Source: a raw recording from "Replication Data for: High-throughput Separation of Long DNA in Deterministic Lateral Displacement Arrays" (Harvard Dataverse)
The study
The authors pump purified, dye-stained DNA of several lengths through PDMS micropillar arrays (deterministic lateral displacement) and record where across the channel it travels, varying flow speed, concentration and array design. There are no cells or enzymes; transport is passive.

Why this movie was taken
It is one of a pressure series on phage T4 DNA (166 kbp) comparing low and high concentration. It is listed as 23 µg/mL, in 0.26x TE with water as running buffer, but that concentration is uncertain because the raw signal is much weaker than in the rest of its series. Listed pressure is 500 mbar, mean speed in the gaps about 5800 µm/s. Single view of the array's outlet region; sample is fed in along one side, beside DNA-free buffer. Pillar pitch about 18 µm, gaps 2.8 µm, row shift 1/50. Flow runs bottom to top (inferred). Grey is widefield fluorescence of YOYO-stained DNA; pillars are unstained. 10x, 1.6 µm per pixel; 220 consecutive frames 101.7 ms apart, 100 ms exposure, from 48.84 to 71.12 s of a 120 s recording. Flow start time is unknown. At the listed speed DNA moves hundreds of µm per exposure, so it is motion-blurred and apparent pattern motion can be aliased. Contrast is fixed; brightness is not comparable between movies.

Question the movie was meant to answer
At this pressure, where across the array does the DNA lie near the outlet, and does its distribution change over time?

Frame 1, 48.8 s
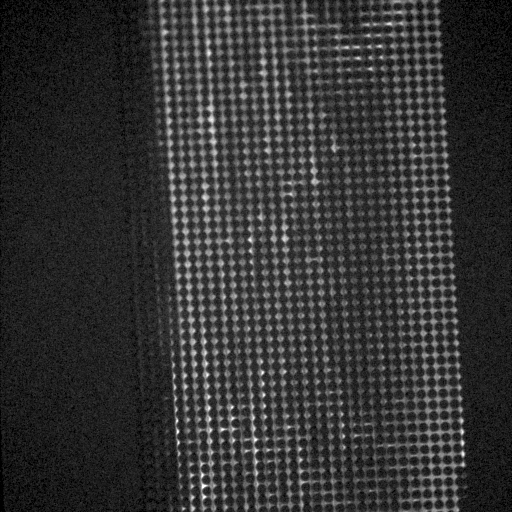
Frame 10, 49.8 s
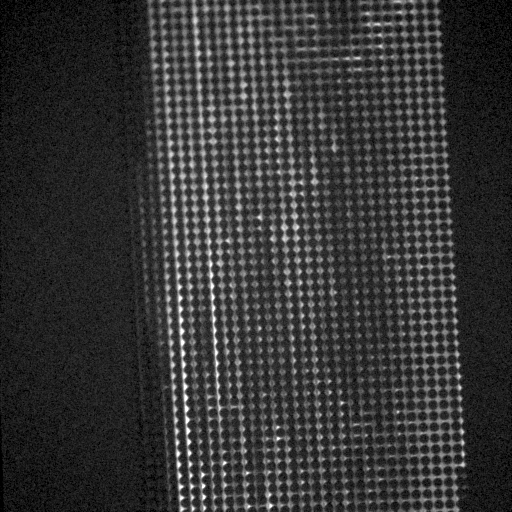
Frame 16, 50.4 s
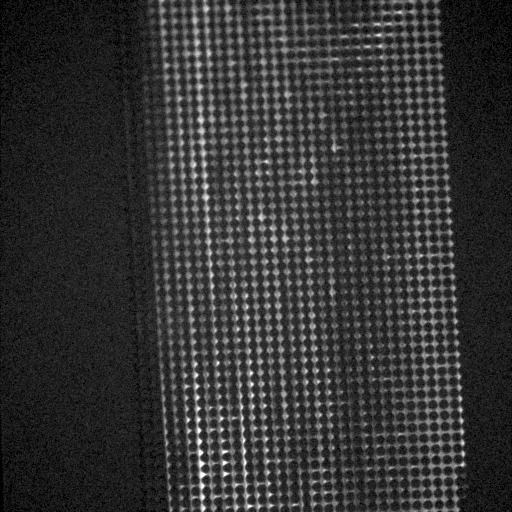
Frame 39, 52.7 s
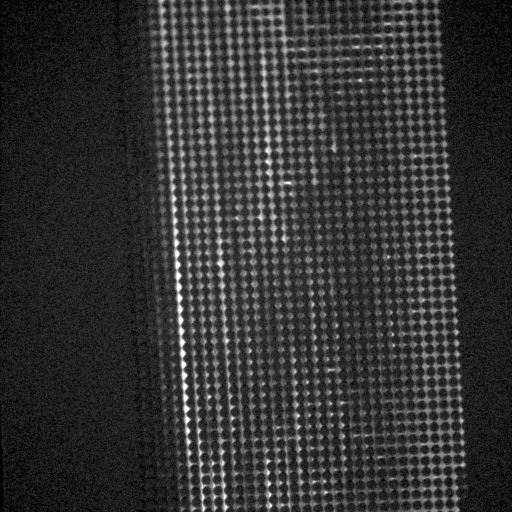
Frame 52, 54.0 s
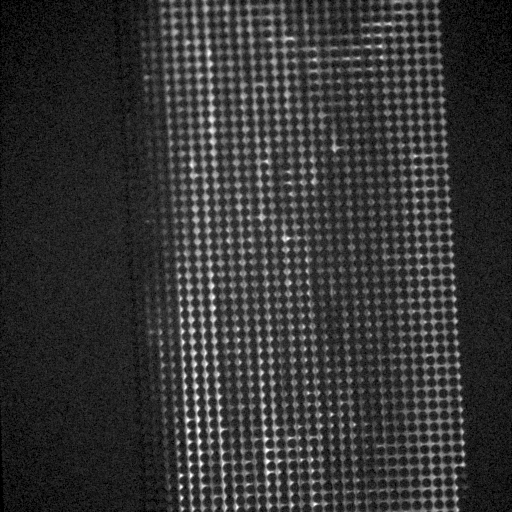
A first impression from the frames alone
DNA is bunched into streams one lane wide, not into waves spanning many lanes. Seen: dense loads often fill one tilted lane while the lanes beside it stay ordinary (49.5, 52.7, 55.1, 62.1, 65.9, 69.8 s). They keep that lane for about 35 rows, and neighbouring lanes rise and fall almost independently. Known: crowded DNA in fast pillar flows can form elastic waves that involve many pillars together. Inference: if the sample is crowded, this is a different pattern, with a disturbance about one pitch wide and lane choice set upstream. Stretched coils may recruit one another into one bumped track. The alternative is clumps or uneven feed loaded lane by lane.

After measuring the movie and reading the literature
Fast DNA travels in nearly independent single lanes
In this sorting chip, bright DNA streaks are one gap wide and only weakly linked to the lanes beside them, but dilute DNA shows the same, and most of the streak length can be explained by DNA moving during the exposure.

Long DNA displaced by this pillar array is expected to stay in one tilted lane between columns of pillars. The question is whether one-lane streaks at 500 mbar show molecules recruiting one another. That cause could not be tested: there is no inlet view, short exposure, tracer or dilution series at this pressure, and the concentration is uncertain.

The observation holds with limits. In 150 of 177 bright events both neighbouring lanes had less than half the excess, against 154.4 expected by chance; at a stricter cut, 113 against 127.5. Neighbours are therefore nearly, not fully, independent. Correlation is 0.076 one lane away and 0.022 or less beyond, similar in both halves of the excerpt. All 19 lanes tested pass their packets on in the same lane. No oblique wave appears at the tested lags.

Averaging matters. DNA moves about 15 rows during each exposure, so streaks of median length 14 rows can be blur. Interior lanes fit compact particles smeared by the exposure. Events cut by the window edge were not flagged, so long ones are under-measured; still, only 4 of 177 reach 30 rows. Background brightness inflated the raw correlations and was removed. Lane binning does not force independence: the same analysis gives 0.33 between adjacent lanes in the crowded 50 mbar movie.

The interpretation is not supported. Three of three dilute movies show the same one-lane width, so it does not require crowding. Lane keeping is weaker evidence there: 13 of 15 lanes at 1000 mbar, 6 of 11 at 100 mbar and 1 of 11 at 50 mbar, and some signal at 1000 mbar exits one lane over. That lane choice precedes the view is seen in the main movie only. Loads are more uneven than equal random units, and more so than in the dilute fast movie; clumps, uneven feed or released stuck DNA are inferred causes.

One feature remains, in one movie. Lanes 15-18 near the front edge carry trains lasting 0.3-0.5 s, in both halves. Weaker cases occur inside the band (4 of 26 lane-halves), and the dilute fast movie has none. Adjacent edge lanes mostly do not share them, but pair 18-19 does. Grouping, shedding and edge wandering all remain open.

The nearest paper is the source, which reports stream fluctuations on a 0.5 mm scale and suggests entanglement. Only lane-resolved numbers and the edge trains are left as new. Low interest.

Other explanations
1. Coils recruiting one another into one lane: not needed for width, since 3 of 3 dilute movies share it. Untested for edge lanes and for the uneven loads. About 0.1.
2. Elastic wave across many lanes: no peak at tested lags; the same measure does find multi-lane structure in the crowded 50 mbar movie (0.33, 0.14, 0.06). Waves longer than the view or the 22 s excerpt are untested. About 0.03.
3. Clumps, uneven feed or shedding of stuck DNA: compatible with the best explanation; persistent bright sites are visible and loads are uneven. Release was not observed. About 0.5 for the edge trains.
4. Sideways wandering of the stream edge: predicts linked edge lanes. Four adjacent pairs from 14 to 18 have p 0.24-0.36, but pair 18-19 is significant (best r 0.22) and its slow correlation is 0.55. About 0.2 for the edge trains.
5. Imaging: brightness offset raised the uncorrected correlations and was removed. Optical bleed could supply part of the one-lane link, though neighbour excess in the dilute 100 mbar movie is near zero (-0.02, -0.05).

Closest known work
Nearest: PMC9611613 (source; opened): same device and DNA, reports stream fluctuations and possible grouping of molecules. Left as new: only the lane-resolved numbers and the edge-lane trains.
PMC10893274 (passages opened): 400 ug/mL lambda DNA; device-scale waves and DNA strands in diagonal streaks; semidilute, different arrays, many pillars.
PMC10603618 (passages opened): large-scale DNA waves in triangular-pillar arrays; different geometry and scale.
PMC5827740 (abstract only, not opened): viscoelastic fluids shift the critical size in displacement arrays; not lane loading.
Keeping to a lane is the basic principle of displacement arrays (established knowledge; principle stated in PMC9611613).

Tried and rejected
Oblique wave: not found. Common-mode brightness: found and removed; excluding frames 84-124 leaves the result unchanged. Lane hopping: not seen in the main movie (19 of 19), unresolved in the dilute movies; lane-fit error, slow transit and the search over many lags are possible reasons. Edge wandering: mostly not significant, one pair against. Fixed-row train test in the slow movies: unusable, because slow motion itself gives 0.27-0.84. Truncation flag for event length: did not work. Molecule counts: not attempted, since depth and concentration are unknown.

